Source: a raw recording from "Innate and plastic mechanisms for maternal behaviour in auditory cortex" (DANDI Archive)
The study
The authors image calcium in excitatory or inhibitory neurons of the auditory cortex of female mice while playing pure tones, recorded pup distress calls, or calls altered in timing. They ask how much of the cortex's sensitivity to pup calls is innate, and how experience with pups and oxytocin shape it.

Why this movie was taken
It is one of many recordings, collected to compare the same kinds of cells before, during and after virgin females are co-housed with a mother and litter. This one is the baseline session of a pup-naive virgin female (C57BL/6), with pure tones in half-octave steps; tone times are not stored. In vivo two-photon imaging of a calcium indicator (type not recorded) in inhibitory neurons; a cell brightens as calcium rises with firing. One grey panel, about 0.256 s per frame, 0 to 59.14 s, an excerpt (raw frames 1036-1269 of 1450). Running mean of 3 frames (0.8 s), slight smoothing, fixed contrast, gamma 0.7, enlarged 1.5-fold. No correction for motion or bleaching, so shifts of the whole field may occur. The averaging blurs fast changes. Scale not recorded; the picture may be rotated or mirrored.

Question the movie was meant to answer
Do inhibitory neurons in the auditory cortex of a pup-naive female change in brightness while tones are played, and if so which cells, when and how often?

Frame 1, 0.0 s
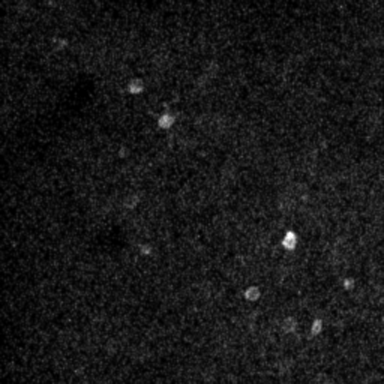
Scattered GABA-releasing interneurons carry the indicator here, in the auditory cortex of a female that has never met pups. About ten somata stand out, widely spaced, as expected for inhibitory cells, which in mouse cortex make up roughly a fifth or less of neurons; the excitatory majority between them is unlabelled. In other work, tones reach these interneurons through thalamic and local excitatory input. Spikes open voltage-gated calcium channels, the indicator brightens within a fraction of a second, and pumps and buffers then clear the calcium over about a second. The GABA they release limits how strongly and how long their neighbours fire. The recording asks which of them tones recruit, before any maternal experience.

At this moment one soma far outshines the rest, while two in the opposite half of the field are moderately bright, one with short stubs of proximal dendrite. Several others form rings with dim centres, the pattern of an indicator kept out of the nucleus, which suggests healthy cells. A few are barely above background. The brightest cell may be firing, or may simply express more indicator or rest at higher calcium; one frame cannot separate these. The dark patches are probably blood vessels shadowing the tissue.

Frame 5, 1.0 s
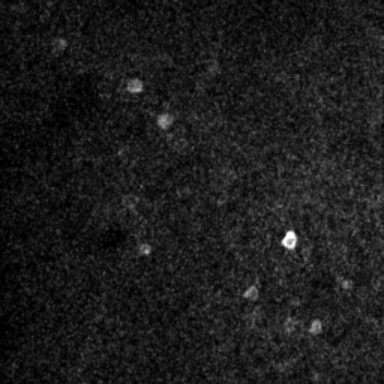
Calcium probably begins to rise in several labelled interneurons and in the network of fine processes between them. The diffuse haze climbs across the whole field over this second, by about a third where it is densest, while the vessels stay dark and the somata hardly move. In a preparation where only inhibitory cells carry the indicator, that haze is mostly their dendrites and axons, so a broad rise suggests many of them receiving input or spiking together. A sound or a change of arousal could drive it; a new depth alone would not readily brighten the whole field, but may add to it.

The brightest interneuron gains signal from about 0.5 s, its cytoplasm now a strong ring around a dimmer nucleus. A soma near the moderately bright cell with dendrite stubs gains about a third, and a compact mid-field soma brightens too, while the elongated cell below the brightest one has barely changed. Not everything fits firing. The interneuron to the lower left turns from a round ring into a wedge, the dendrite stubs fade, and a small soma near the field's edge dims. Calcium does not reshape a soma this fast, so the plane has probably tilted or slipped slightly as well.

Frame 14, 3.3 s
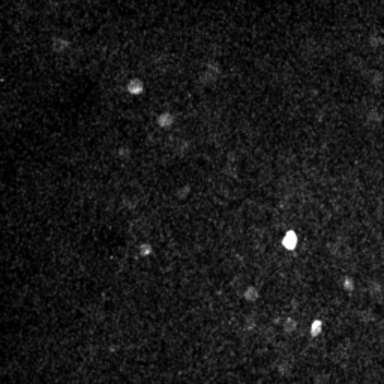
Two interneurons are now probably firing in a sustained way, and at least three others rise with them more modestly. The clearest case is the elongated soma below the brightest one: it more than doubles between 1.0 and 1.5 s, keeps its elongated outline and stays high to 3.3 s. Because calcium is normally cleared within about a second or so, the plateau suggests repeated spikes rather than one brief burst. The brightest interneuron climbs more slowly, its dim centre filling in while its outline holds. That fits rising calcium, but the display is saturated there, and a cut nearer the cell's edge could also hide the nucleus.

The small soma near the field's edge, the soma beside the multipolar cell and the compact mid-field soma each end a third to four-fifths brighter than at 1.0 s. The dim ring-shaped cell beside the elongated one and the ring-shaped cell to the lower left end little changed, so the rise is shared by a subset rather than by the whole field. The haze peaked first and eases slowly as the somata stay bright. In cholinergic interneurons of the striatum, labelled just as selectively, the neuropil signal also precedes that of single somata and fades sooner, and reflects the collective firing of the labelled cells (PMC6338468). Without tone times, sound-driven and spontaneous firing cannot be separated.

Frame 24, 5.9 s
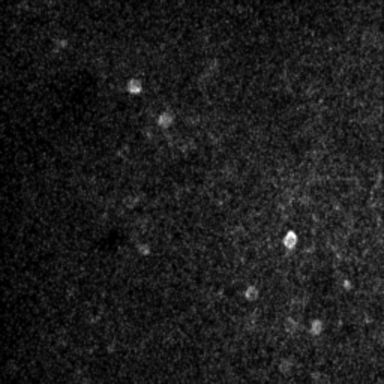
Both active interneurons are probably firing less now, and their calcium is being cleared. The elongated soma fades by more than half between 3.3 and 4.6 s, its outline kept, then levels off. The brightest interneuron declines more slowly, its dim centre reopening from about 3.8 s until a clear ring is back by about 5 s. Saturation hides the start of its fall. The slower decay suggests tapering spikes, or calcium lingering in a cell with more indicator to buffer it. The small soma near the field's edge and the compact mid-field one fall over the same seconds, while the soma beside the multipolar cell dips and recovers, so recruitment and recovery are not uniform. The tissue also shifts sideways for a moment near 4.5 s without any rise in haze, which may shave some signal but does not restore it afterwards.

By 5.9 s the haze rises abruptly and fine threads appear in it. Dendrites and axons of labelled interneurons are probably taking up calcium across the field, perhaps with a sound or a change of state: the somata keep their positions, the cell to the lower left keeps its ring, and the tissue is no longer moving sideways. A change of depth may help some threads come into view.

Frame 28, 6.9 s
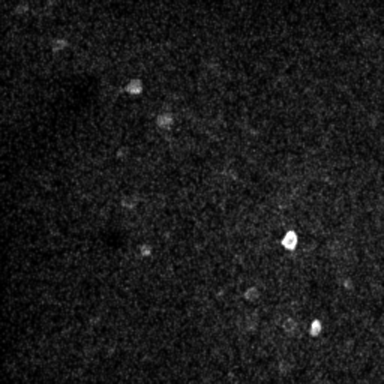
The same two interneurons probably begin a second firing episode. The elongated soma climbs steeply from about 6.4 s and has about doubled by 6.7 to 6.9 s, while the brightest cell's cytoplasm thickens into a nearly filled body. The small soma near the field's edge and the ring-shaped cell to the lower left dim by about a third, so the rise is selective, and unlike the first episode it leaves the small soma out.

The haze comes first. It peaks around 6.1 to 6.4 s, some 70% above its level a second earlier where it is densest, and fades as the somata brighten, the same order as near 1 s. Because it spreads across the field while vessels stay dark and the somata hold their places, it is more likely a burst of calcium in interneuron dendrites and axons than a slip in depth, though a slip could add to the threads. The elongated and brightest cells would then be taking part in a brief population event. A recurring tone could recruit it; so could a change of arousal, although in auditory cortex arousal affects individual interneurons of at least one class in different directions (PMC10216262). A repeat after about five seconds fits either.

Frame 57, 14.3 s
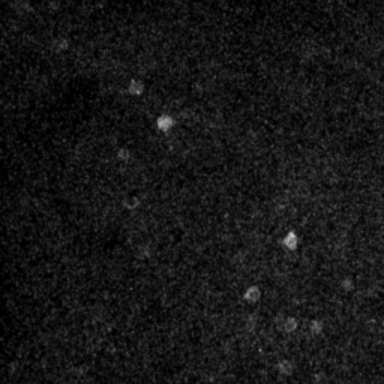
The second firing episode in the two active interneurons probably winds down as calcium is cleared, and by the end most of the active cells are at their lowest so far. The elongated soma fades to about half between 6.9 and 9.5 s, and the brightest cell's cytoplasm thins over the same period. Several seconds of decline, slower than clearance alone usually takes, suggests spiking that tapers off. The soma beside the multipolar cell stays high to about 7.5 s and then halves by 9.7 s, a later course than the pair's, while the compact mid-field soma climbs to a peak near 10 s.

Near 10.5 s the tissue shifts sideways: the brightest and elongated cells dip, while the multipolar soma and the small soma near the field's edge jump up. Opposite changes at such a moment fit cells cut at new levels. The pair and the soma beside the multipolar cell then rise together to about 11.8 s, somewhat above their level before the shift. A small third episode is possible, but their previous outlines return with the brightness, so part of it is tissue moving back into plane.

By 14.3 s these three cells, the mid-field soma and the small edge soma have all dimmed, while the multipolar soma brightens. Loss of calcium could dim them together; the opposite change in the multipolar cell again points to some shift in depth.

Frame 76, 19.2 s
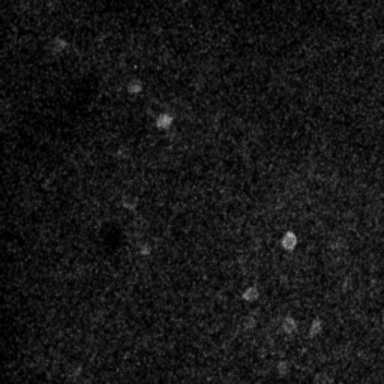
Neither previously active interneuron fires in a clear new episode over these five seconds, and the cells that rose with them earlier are quiet too. The brightest cell keeps a ring of cytoplasm around a dim nucleus at only about half its opening brightness. The elongated soma brightens slightly by about 15.4 s and fades again by 17.9 s, staying far from its level near 3 or 7 s. The small soma near the field's edge, the compact mid-field soma and the soma beside the multipolar cell all stay near their lowest levels, and the haze is flat. A shared pause in drive would explain this most simply. The dim ring-shaped cell beside the elongated one is clearer than before, however, so the plane may also lie slightly away from the active cells.

The brightest cell still outshines the others, if by less than at the start, so part of its lead probably comes from more indicator or higher resting calcium, though steady low-rate firing could add to it. The ring-shaped cell to the lower left becomes a wedge, again fitting a new cut.

The two episodes began about five seconds apart, but no clear third appears here. That argues against a response to every tone at that interval, though tuning to only some frequencies remains possible.

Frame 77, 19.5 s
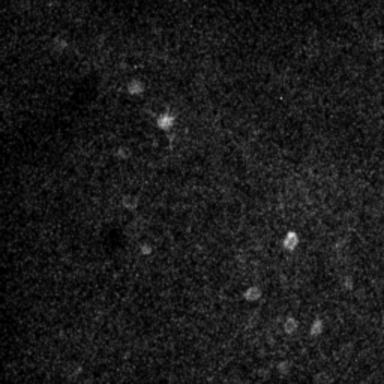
Calcium probably starts to rise across the labelled population in this quarter second, at the same moment as a small movement of the brain, so a firing response in any one cell is not yet secure. The haze gains about a quarter over the whole field. The brightest interneuron gains about a third and turns angular, with a bright cap on one side of its nucleus. The elongated cell, the soma beside the multipolar cell and the small soma near the field's edge also brighten from their quiet levels, while the dim ring-shaped cell beside the elongated one hardly changes. Most somata are displaced in the same direction by a small fraction of their width, and a new cut could explain part of this.

The multipolar soma changes most visibly. It brightens by about half, and several thin proximal dendrites now radiate from it, a form shared by several interneuron classes. Calcium entering soma and dendrites during a burst of spikes could do this, and the concurrent rise elsewhere makes that plausible, but a plane that newly catches the dendrites would look the same.

Near 1 and 6 s, a similar rise of the haze came just before the two firing episodes, without a comparable sideways jolt. If the brightest and elongated cells now climb while holding their outlines, the haze rather than the jolt would be the consistent forerunner.

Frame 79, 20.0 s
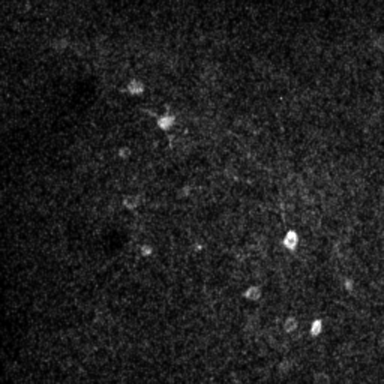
The brightest interneuron and the elongated one below it probably begin a third joint firing episode, this time with several other cells. The elongated cell nearly triples between 19.5 and 20.0 s while keeping much the same outline, and the brightest cell's cytoplasm thickens into an intense ring. The small soma near the field's edge and the compact mid-field soma about double, and the soma beside the multipolar cell gains about two-thirds. The dim ring-shaped cell beside the elongated one and the one to the lower left gain much less, so the rise is selective, though broader than a pair.

The haze peaks now, about half above its quiet level where it is densest. A thin dendrite runs upward from the brightest soma, and the multipolar cell is at its brightest with its dendrites still showing. Calcium may be filling these processes, but small spots also emerge elsewhere just after the sideways shift, so a new depth probably contributes.

The order is the one seen near 1 and 6 s: haze first, these cells rising with or just behind it. Shared input to many interneurons would produce it. Here a jolt came too, so movement, arousal or a startling sound could be the source, and the movie cannot choose between them.

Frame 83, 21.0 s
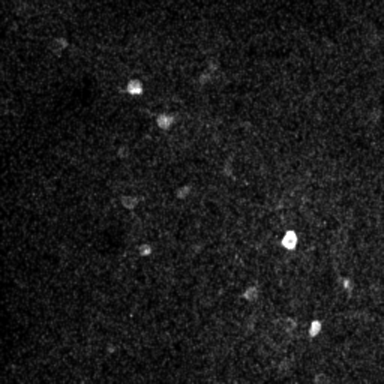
The brightest interneuron probably keeps firing through this second, and the elongated one below it holds its high calcium. The brightest soma's cytoplasm thickens until only a pinpoint of nucleus stays dim, while the elongated cell, after its steep rise, roughly levels off. A plateau lasting a second suggests continued spikes, although saturation hides how much the brightest cell changes.

The soma beside the multipolar cell is probably recruited as well, with a slower climb. It doubles again over this second and ends about five times brighter than at 19.2 s, in the same place and with much the same round outline. Its intense crescent on one side is uneven, so a new cut through its cytoplasm may exaggerate the gain but seems too small a cause for all of it. The small soma near the field's edge keeps brightening more gradually, and the compact mid-field soma stays high; both could be recruited more weakly.

The multipolar cell goes the other way, losing most of its thin dendrites and about a third of its brightness. Small bright spots vanish too, and a faint soma emerges mid-field and then weakens. The haze eases. Calcium leaving fine processes would look like this, but some drift in depth probably continues underneath; the dendrite above the brightest soma fades while that soma brightens, which suggests focus affected its visibility.

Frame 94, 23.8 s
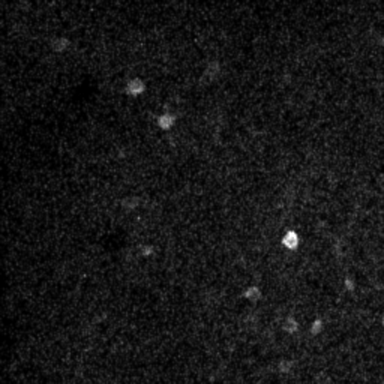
The third firing episode probably winds down here: spiking tapers in the two active interneurons, and pumps clear their calcium. The elongated cell has dimmed by 21.5 s, recovers slightly at 22.0 s, then falls to a small fraction of its peak by 23.8 s, keeping its elongated form. The brightest cell stays nearly filled until about 22 s. Its nucleus then reopens, leaving a thinner ring of cytoplasm, the same slower course as after the first episode; saturation again hides the start of its fall.

The ring-shaped cell between them and the one to the lower left change little, so bleaching or a general loss of signal cannot explain the decline.

The soma beside the multipolar cell loses its intense crescent mostly by 22.5 s, while the multipolar soma stays fairly steady. Its rise and fall alongside the active pair modestly support recruitment, but a faint mid-field soma vanishes meanwhile, so drift in depth remains possible. The small soma near the edge fades too, equally ambiguously.

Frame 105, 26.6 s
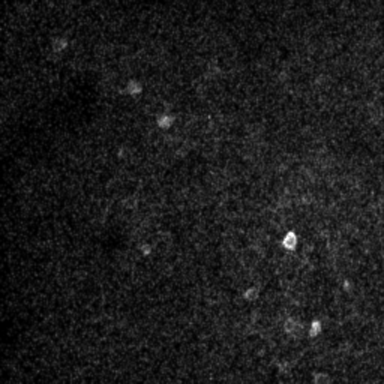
The elongated interneuron probably fires a smaller burst largely by itself here, while the brightest cell keeps clearing calcium. The elongated soma more than doubles between 23.8 and 24.8 s, holds to about 25.1 s, then dims modestly, reaching about two-thirds of its level near 20 to 21 s. The brightest cell's cytoplasm meanwhile thins to a clean ring around its nucleus, with at most a slight bump near 25 s. If the rise is firing, the two cells share some drive but are not locked together: each probably has inputs or sound preferences of its own. A brief sideways shift of the tissue near 24 s comes just before it, so a change of plane may contribute at the start, but the elongated cell is still bright a second after the tissue has settled. The small soma near the field's edge gains about a third over the same second, so it may share the burst. No rise of the haze comes first, which sets this burst apart from the joint episodes.

By 26.6 s the haze and fine threads rise again across the field while the somata stay in place, probably another brief calcium rise in interneuron processes. The elongated cell is already about a third brighter than at 25.9 s and the brightest one has begun to gain, so whether both now climb as steeply as at 20 s is a useful test.

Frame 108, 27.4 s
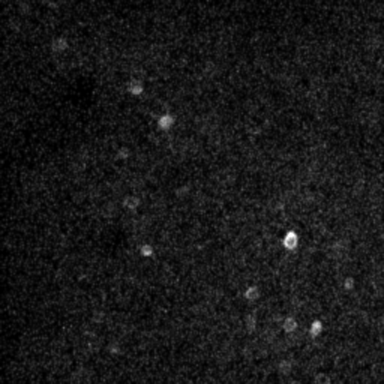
The elongated interneuron probably fires only a modest burst here, and the brightest one barely joins. The elongated soma peaks at about 26.9 s, roughly half brighter than a second earlier, then falls back by 27.4 s. The brightest cell thickens only slightly, gaining about a quarter over its level at 25.9 s, and keeps an open ring around its nucleus. In the earlier episodes both cells climbed much further within about half a second, so a rise of the haze does not guarantee a strong response in these two: the population event may have been smaller, or driven by a sound they prefer less. The order, haze at 26.6 s and then the elongated cell, is nevertheless the same.

The compact mid-field soma about doubles by 27.4 s, later than the elongated cell. Firing could do this, though its outline also grows rounder and fuller, so a cut nearer its middle may contribute.

The haze and threads fade within about a second, as calcium in fine processes would when the drive stops. From about 27 s the tissue also starts to shift sideways: the small soma near the field's edge sharpens into a ring, the dim neighbour of the elongated cell does too, and faint ring-shaped somata emerge mid-field. That part of the change is probably a new depth.

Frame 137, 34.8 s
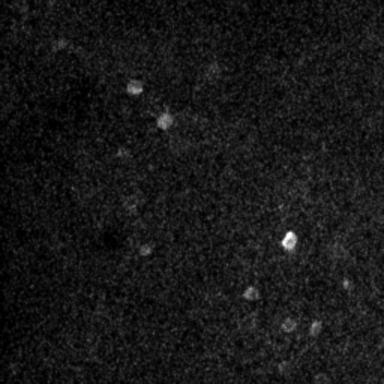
The labelled interneurons show no clear sustained joint firing here, so calcium probably stays near its recent level with at most brief bursts. The elongated cell dims by 28.7 s, brightens at about 30.0 s, then fades again. The brightest cell gains slightly at 30.0 s too, and so do the small soma near the field's edge and the soma beside the multipolar cell, so a weak shared burst is possible, but outlines shift as well and a change of depth may contribute.

Near 31.7 s the haze rises once more, by about a third where it is densest, and this time the ring-shaped cell to the lower left brightens by roughly two-thirds while the brightest and elongated cells keep dimming. That cell holds its ring as it brightens, so it may be responding in turn: a population event can recruit different somata on different occasions, as sounds of different pitch would. A slip follows closely, however. By about 32.3 s the tissue has moved sideways, and the brightest cell and the elongated one are both dim and blurred. The brightest cell's ring returns by 33.5 s. Its dim centre partly filled while the cell dimmed, so a filled nucleus alone is weak evidence of calcium.

By 34.8 s the brightest cell strengthens while the elongated one weakens. Independent firing could do this, but so could a still-changing depth. The mid-field soma that brightened at 27.4 s has faded, which does not separate firing from a new cut.

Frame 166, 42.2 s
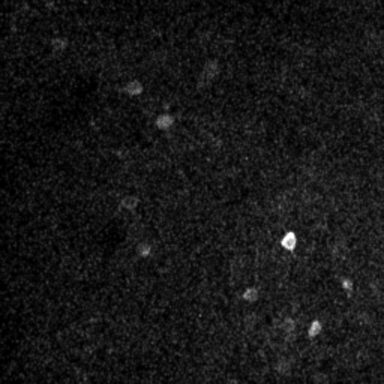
The elongated interneuron probably fires two short bursts here, each cleared within a second or two, rather than another sustained episode. Its soma is clearly brighter at 36.1 s, dimmer by 37.4 s, brightest at 39.7 s and lower again by 41.0 s, ending above its starting level. The brightest cell shares the first burst at most: its cytoplasm thickens at 36.1 s and thins to a ring by 37.4 s. It fills again at 38.4 s, but its outline rounds and the dim neighbour of the elongated cell blurs into a disc, so a new depth may explain that. At 39.7 s, its ring has reopened while the elongated cell peaks, which supports partly separate drive, as suggested at 26.6 s.

Slow drift probably continues: that dim neighbour and the soma beside the multipolar cell both fade, while a mid-field ring becomes clearer by 42.2 s. The bursts, about 3.6 s apart, could follow tones or be spontaneous.

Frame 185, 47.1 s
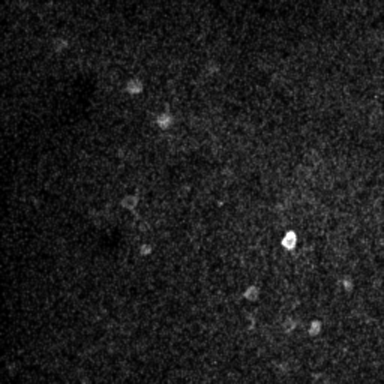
The brightest interneuron and the elongated one probably fire together in a fourth sustained episode, then clear their calcium. The elongated soma dims slightly by 43.0 s, more than doubles by 43.8 s, stays high to about 45 s and has lost over half by 46.3 s. The brightest cell fills by 44.5 s while keeping its outline, and its nucleus reopens only after 45.6 s, the same slower course as before, with saturation hiding its peak. The ring-shaped cell to the lower left rises far less.

The small soma near the field's edge rises by about two-thirds by 44.5 s and fades by 46.3 s, closely in step with the pair, so it is probably recruited too, although a process beneath it comes and goes with focus. The soma beside the multipolar cell more than doubles, climbing later and peaking near 45.6 s, as it lagged in the third episode. The compact mid-field soma also rises and falls. So perhaps five interneurons share this event.

The haze rises with the somata, by about a quarter, rather than clearly ahead of them. No sideways jolt precedes the rise, which weakens the movement link. Shared input, from sound or internal state, remains possible. The tissue shifts briefly near 46.2 s, and by 47.1 s the haze climbs again, more strongly than during the episode, with no new gain in the elongated cell; a mid-field ring gains a process, so a new depth may add to what is otherwise probably calcium in fine processes.

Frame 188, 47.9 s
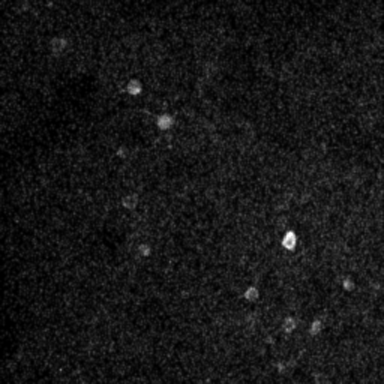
The brightest interneuron and the elongated one probably go on clearing calcium after the fourth episode, with no new joint firing. The elongated soma fades gradually from 47.1 to 47.9 s, and the brightest cell's cytoplasm dims slightly around an open nucleus, although a changing depth could contribute to both declines.

The haze has peaked and fades steadily back to its quiet level within about three-quarters of a second. This is the plainest case so far of a field-wide rise that neither of the two most active cells joins. If it is calcium in interneuron dendrites and axons, then other labelled cells, including some outside this plane, must have supplied it; the pair may have been left insensitive by its recent long episode or may not be tuned to the input. The soma beside the multipolar cell does rise again slightly between 46.5 and 47.6 s, but it also grows rounder, with one bright side.

Some change of level goes on as well. The mid-field ring loses its process and weakens, the elongated cell's dim neighbour sharpens into a ring, and a thin dendrite emerges from the multipolar soma by 47.9 s. Calcium entry could reveal that dendrite, but the simultaneous changes elsewhere favour a new cut.

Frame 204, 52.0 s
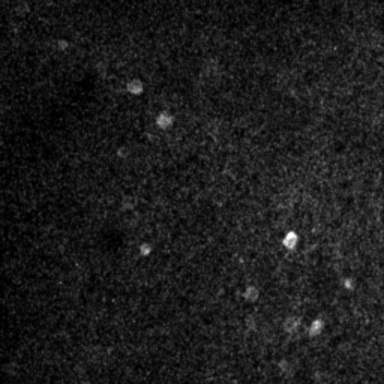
The brightest interneuron and the elongated one probably fire together in a fifth episode, after their calcium has fallen to a low level. From 47.9 to 49.2 s, the brightest soma dims markedly while keeping its outline, so clearance is likely. By 49.9 s it is little brighter than the multipolar cell, which has itself brightened, and its rounder shape suggests a new depth too. This weakens the 19.2 s view that its lead comes partly from extra indicator or a high resting level: continuing spikes probably contribute more.

The brightest cell recovers by 50.7 s. The elongated cell follows, jumping four- to fivefold from its low to a peak near 51.4 s, and has lost about a third by 52.0 s, suggesting a shorter burst. The brightest one climbs to about 51.5 s and then also slips back a little. The ring-shaped cell to the lower left hardly gains.

The small soma near the field's edge and the compact mid-field one each more than double by 51.5 s, peaking with the elongated cell, and both keep their places, so wider recruitment is probable. The soma beside the multipolar cell rises too. The haze climbs mainly afterward, through 52.0 s, as the elongated cell's neighbour blurs. The order is therefore the reverse of the first three episodes, and this population event, or any slip that accompanies it, cannot have triggered the firing.

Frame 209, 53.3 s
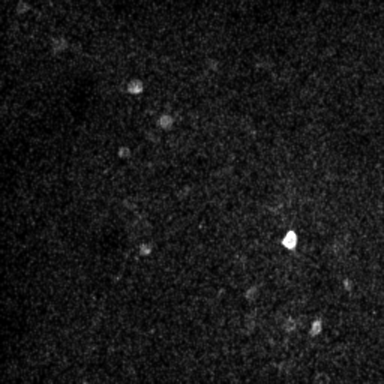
The brightest interneuron probably fires again or more strongly, without an equal response from the elongated one. The brightest soma dips slightly at 52.2 to 52.5 s, then climbs from 52.7 s, gaining about three-quarters, until its nucleus is nearly hidden at 53.3 s. This time filling comes with a clear gain in brightness, unlike at 32.3 s, though the soma also turns angular, so a new cut may contribute. The elongated cell has faded by 52.5 s, recovers only slightly and keeps a dim centre, which supports partly separate drive.

The haze peaks at 52.2 to 52.5 s, about two-thirds above its quiet level, spread over the whole field with a thin neurite above the brightest soma, and fades as that soma brightens. That is again haze first and soma second, now for one cell of the pair. The soma beside the multipolar cell follows the same course, about half brighter by 53.3 s, so these two may share this input while the elongated cell does not. Much of the haze is probably calcium in interneuron processes.

The tissue does shift slightly at the same moment, the cell to the lower left fades, the multipolar soma rounds and dims, and a small ring-shaped soma below it brightens, so part of the change is a new cut. The small soma near the field's edge fades from its 51.2 s gain, fitting clearance or defocus.

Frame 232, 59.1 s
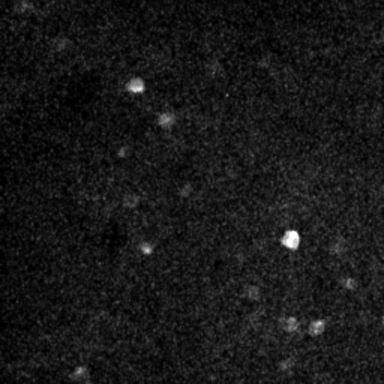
The elongated interneuron probably fires a sixth episode: its soma doubles between 56.1 and 56.8 s while keeping its outline, about as bright as in the second episode, and has faded by 58.1 s as calcium is cleared. The brightest cell stays high to about 54.5 s, thins to a clearer ring by 55.5 to 56.1 s, then gains about a third and refills by 57.6 to 58.1 s. It probably joins in with a slower course, as before, although saturation leaves its size uncertain. The small soma near the field's edge and the soma beside the multipolar cell rise over the same seconds, each by more than half, the latter again late. The ring-shaped cell to the lower left does not follow, and the haze hardly rises, so an episode does not need a strong field-wide event.

From about 58.2 s the tissue clearly slips: the whole field moves, the elongated soma turns round and patchy, its dim neighbour strengthens, and a soma emerges at the field's edge. The further brightening beside the multipolar cell after that is not interpretable.

Across the minute, two interneurons were probably active repeatedly, often together but not in lockstep, at irregular intervals. Three more, the small edge soma, the soma beside the multipolar cell and the compact mid-field one, rose and fell with them often enough to be probable weaker partners. The multipolar cell and the ring-shaped cells did not follow the pair. Without tone times, this cannot establish sound responses.

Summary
Inhibitory interneurons in auditory cortex turn spikes into brief calcium rises, which pumps and buffers clear. In other work, the GABA they release limits how strongly and how long neighbouring neurons fire. Here two of about ten clearly visible somata were probably active repeatedly: the brightest one and an elongated one below it. Their joint episodes rose near 1.5, 6.4, 20, 43.5, 51 and 56.5 s. The elongated cell usually rose steeply, about two- to fivefold, and dimmed first, while the brightest often stayed high for a second or more longer. Smaller rises of the elongated cell near 24.8, 26.9 and 39.7 s, and of the brightest near 53 s, suggest partly separate inputs. Three other somata probably took part more weakly: the small one near the field's edge, the one beside the multipolar cell and a compact mid-field one. Near 14 to 19 s all five were quiet. Several times, most strongly near 6, 20, 47 and 52 s, a haze of fine processes brightened across the whole field for about a second, probably calcium in interneuron dendrites and axons. Slips of the tissue also altered outlines, most clearly near 10.5, 14, 32 and after 58 s.

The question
The movie answers this partly. Two inhibitory neurons probably changed brightness through firing, in about six joint episodes at irregular intervals of roughly 5 to 24 s. The best evidence is the elongated cell's steep rise at 19.5 to 20.0 s and its fall by 23.8 s, and the rise and fall at 43.0 to 46.3 s, with its outline kept. Three more cells followed the pair over the minute far better than chance (correlations of about 0.45 to 0.75), while the ring-shaped cells and the multipolar cell did not, so the changes are neither a general brightening nor common to every cell. Their recruitment is probable but less certain, because slips in depth also change them. Without tone times, the movie cannot say whether any change was sound-driven. Depth shifts, saturation and averaging make the count approximate, and a silent cell may prefer untested sounds.

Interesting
1. About five well-separated interneurons often rose together, but not in lockstep. They may share thalamic, local or neuromodulatory input; electrical coupling, known between interneurons of one class, is less certain at this unknown spacing. Confidence is moderate for the bright pair and lower for the other three. Correlating motion-corrected traces with and without tones, then paired recordings, would test this.

2. The brightest cell usually declined more slowly, and the soma beside the multipolar cell tended to peak late as well. They may keep spiking, belong to another interneuron class, or hold more indicator that buffers calcium. Confidence is moderate that the courses differ and low about why, because saturation hides the brightest cell's peak. Unsaturated imaging with simultaneous cell-attached recording and subtype markers would separate these.

3. The haze rose just before or with the first four joint episodes and led the elongated cell by about a quarter to half a second on average. In striatal cholinergic interneurons, a neuropil signal that precedes the somata reflects the collective firing of the labelled cells (PMC6338468); the same may hold here. Confidence is moderate that the haze is mainly calcium, because vessels stayed dark and several sideways jolts, such as those near 4.4 and 10.6 s, brought no haze. Confidence is low that it triggers the pair: the haze near 31.7 and 47 s brought no joint episode, and that near 52 s followed one. A sound or a change in arousal could drive it. Tone times, with running, face and pupil tracking and a calcium-independent second fluorophore to measure depth shifts, would test it.

